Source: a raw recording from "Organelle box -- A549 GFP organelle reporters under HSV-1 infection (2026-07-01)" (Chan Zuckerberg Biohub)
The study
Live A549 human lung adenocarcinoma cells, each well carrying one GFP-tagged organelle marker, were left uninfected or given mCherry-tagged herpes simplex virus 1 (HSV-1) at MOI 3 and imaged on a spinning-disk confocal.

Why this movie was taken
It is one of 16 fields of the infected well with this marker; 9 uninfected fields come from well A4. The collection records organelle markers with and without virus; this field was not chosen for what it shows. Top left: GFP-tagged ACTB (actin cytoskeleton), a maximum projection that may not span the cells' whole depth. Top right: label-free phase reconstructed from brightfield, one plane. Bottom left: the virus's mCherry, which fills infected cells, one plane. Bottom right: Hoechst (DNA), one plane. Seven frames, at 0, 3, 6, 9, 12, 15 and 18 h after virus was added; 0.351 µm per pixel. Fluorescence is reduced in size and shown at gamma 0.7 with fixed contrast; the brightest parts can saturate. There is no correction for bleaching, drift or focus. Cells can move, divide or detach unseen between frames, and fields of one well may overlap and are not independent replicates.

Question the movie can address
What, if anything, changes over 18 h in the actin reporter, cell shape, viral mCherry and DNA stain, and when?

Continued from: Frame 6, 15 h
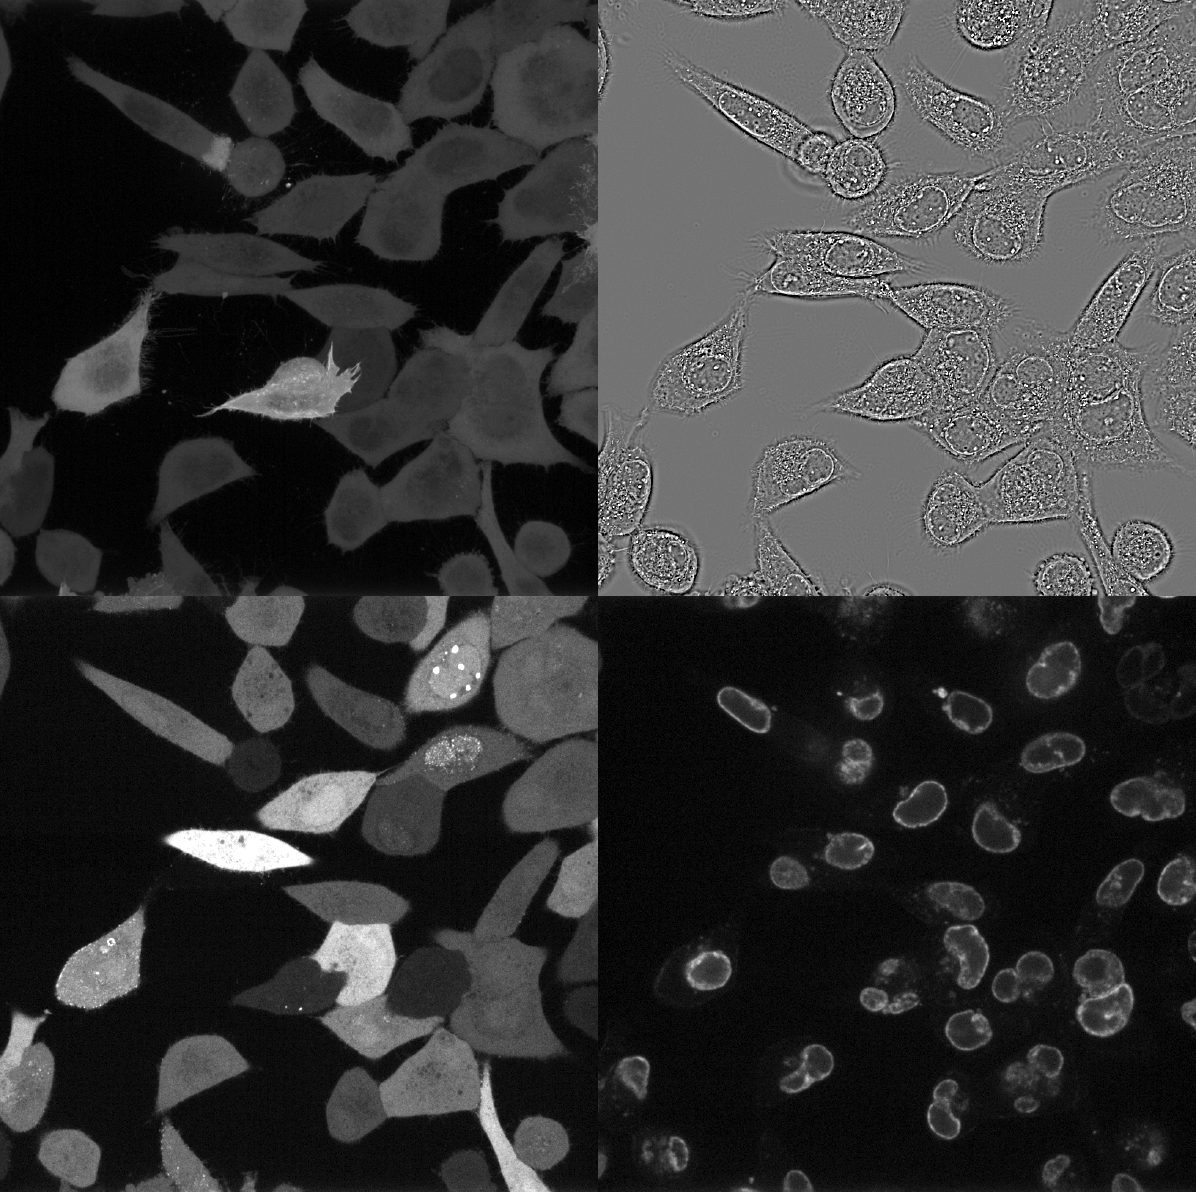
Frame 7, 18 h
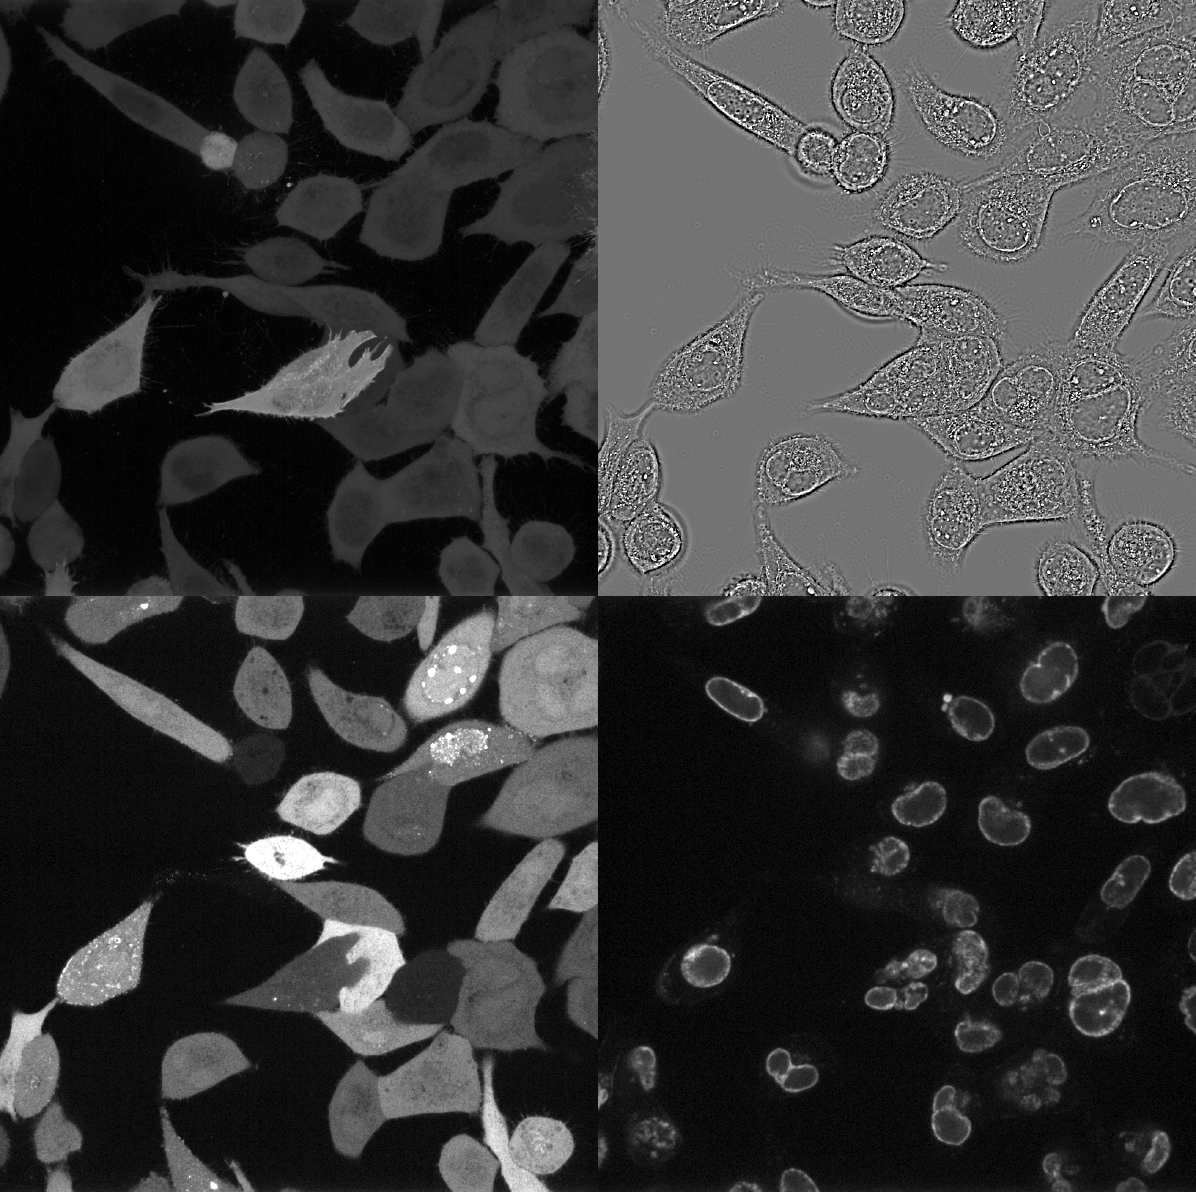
Contraction now coincides with heavy viral output in two strong expressors: the brightest spindle cell has shortened from about 50 to 30 µm into a compact lens with spiky ACTB-positive projections, and its bright neighbour has drawn in its tapered ends. Weakened adhesion under continuing cortical tension would explain this. The link is not strict, since another strong expressor remains spread and a barely positive spindle cell has also thinned, leaving a long ACTB-positive tail. The lens-shaped cell's nucleus, hollow at 15 h, now holds patchy DNA, perhaps from late chromatin damage or a change in height.

mCherry rises modestly in many weaker cells. The granule-filled nucleus brightens and fine puncta appear in that cell's cytoplasm, while the first marginal cell gains many dispersed puncta. Assembled particles moving outward would fit, but so would aggregates or vesicles.

The multinucleate ACTB-bright cell has spread farther, its lobed front indenting or overlapping the bright neighbour as its own mCherry increases. Through 18 h, then, infection leaves actin-driven spreading possible in single cells, with no clear widespread lysis. The sheet itself has not recovered: cells cover about half the field, whereas uninfected sheets are essentially closed.

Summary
A549 cells stay flat by balancing cortical actin tension against adhesion, and HSV-1 reprograms the nucleus and makes new viral proteins. At 0 h the cells formed a spread sheet with interphase-like nuclei and no detectable mCherry. By 3 h marginal cells were contracting, and by 6 h many had rounded or narrowed, leaving ACTB-positive retraction fibres; mCherry was just detectable in a few, and one of these already had a hollowing nucleus. At 9 h about half the cell area was mCherry-positive, some neighbours seemed to have fused, and about 40% of measurable nuclei were hollow and rimmed, consistent with replication compartments displacing host chromatin. By 12 h nearly all cells were positive and most nuclei hollow, while some contracted cells respread. By 15 h two cells concentrated mCherry in nuclear foci or granules. At 18 h two strong expressors contracted, while others stayed spread. One very bright cell was lost early, but there was no clear widespread lysis.

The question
Largely answered for timing. Cell shape changes first: cover falls from 80% at 0 h to 77, 58 and 43% at 3, 6 and 9 h, then recovers only to about 50%. Three uninfected fields instead spread from 69–75% to 96–100%, and another infected field contracts on the same schedule, so ordinary migration and imaging are not the cause. ACTB-GFP redistributes into retraction fibres, spikes and ruffles without consistent collapse; its brightness is an unsafe measure of filament content. mCherry is first detectable at 6 h, covers 54% of cell area at 9 h and 92% at 12 h. Hollow nuclei begin in one cell at 6 h and reach 22 of 25 by 12 h, against about a tenth in uninfected fields. Hoechst dims more than in uninfected cells, so bleaching is only part of that loss. No clear mitotic figure appears here, although uninfected fields show them. Whether the uninfected well received mock inoculum is unknown.

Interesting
First, rounding precedes visible mCherry and reverses in some cells as mCherry climbs. The uninfected fields make an early viral effect the likelier cause; a contribution from the inoculum is not excluded. Mock inoculum and UV-inactivated virus, with frequent imaging, would separate them.

Second, cytoplasms seem to merge. Two neighbours with different ACTB-GFP at 3 h share even mCherry from 6 h and their nuclei come together, and another spread cell gathers at least three nuclei by 9 h. The ACTB-bright cell with nuclear blebs becomes two bodies (9 and 12 h), then one multinucleate cell with late mCherry, through failed division or fusion. HSV-1 glycoproteins can fuse cells (PMC8472851); overlap and identity across 3 h gaps limit certainty. Minutes-scale imaging with a membrane marker would test it.

Third, mCherry becomes granular in one nucleus from 12 h and forms large foci in another, while most cells stay diffuse; cytoplasmic puncta follow in the granular cell by 18 h. Assembly sites with outward movement, or aggregates, could explain this. Identifying the fusion partner, then staining for ICP8 and capsid or using correlative electron microscopy, would tell.

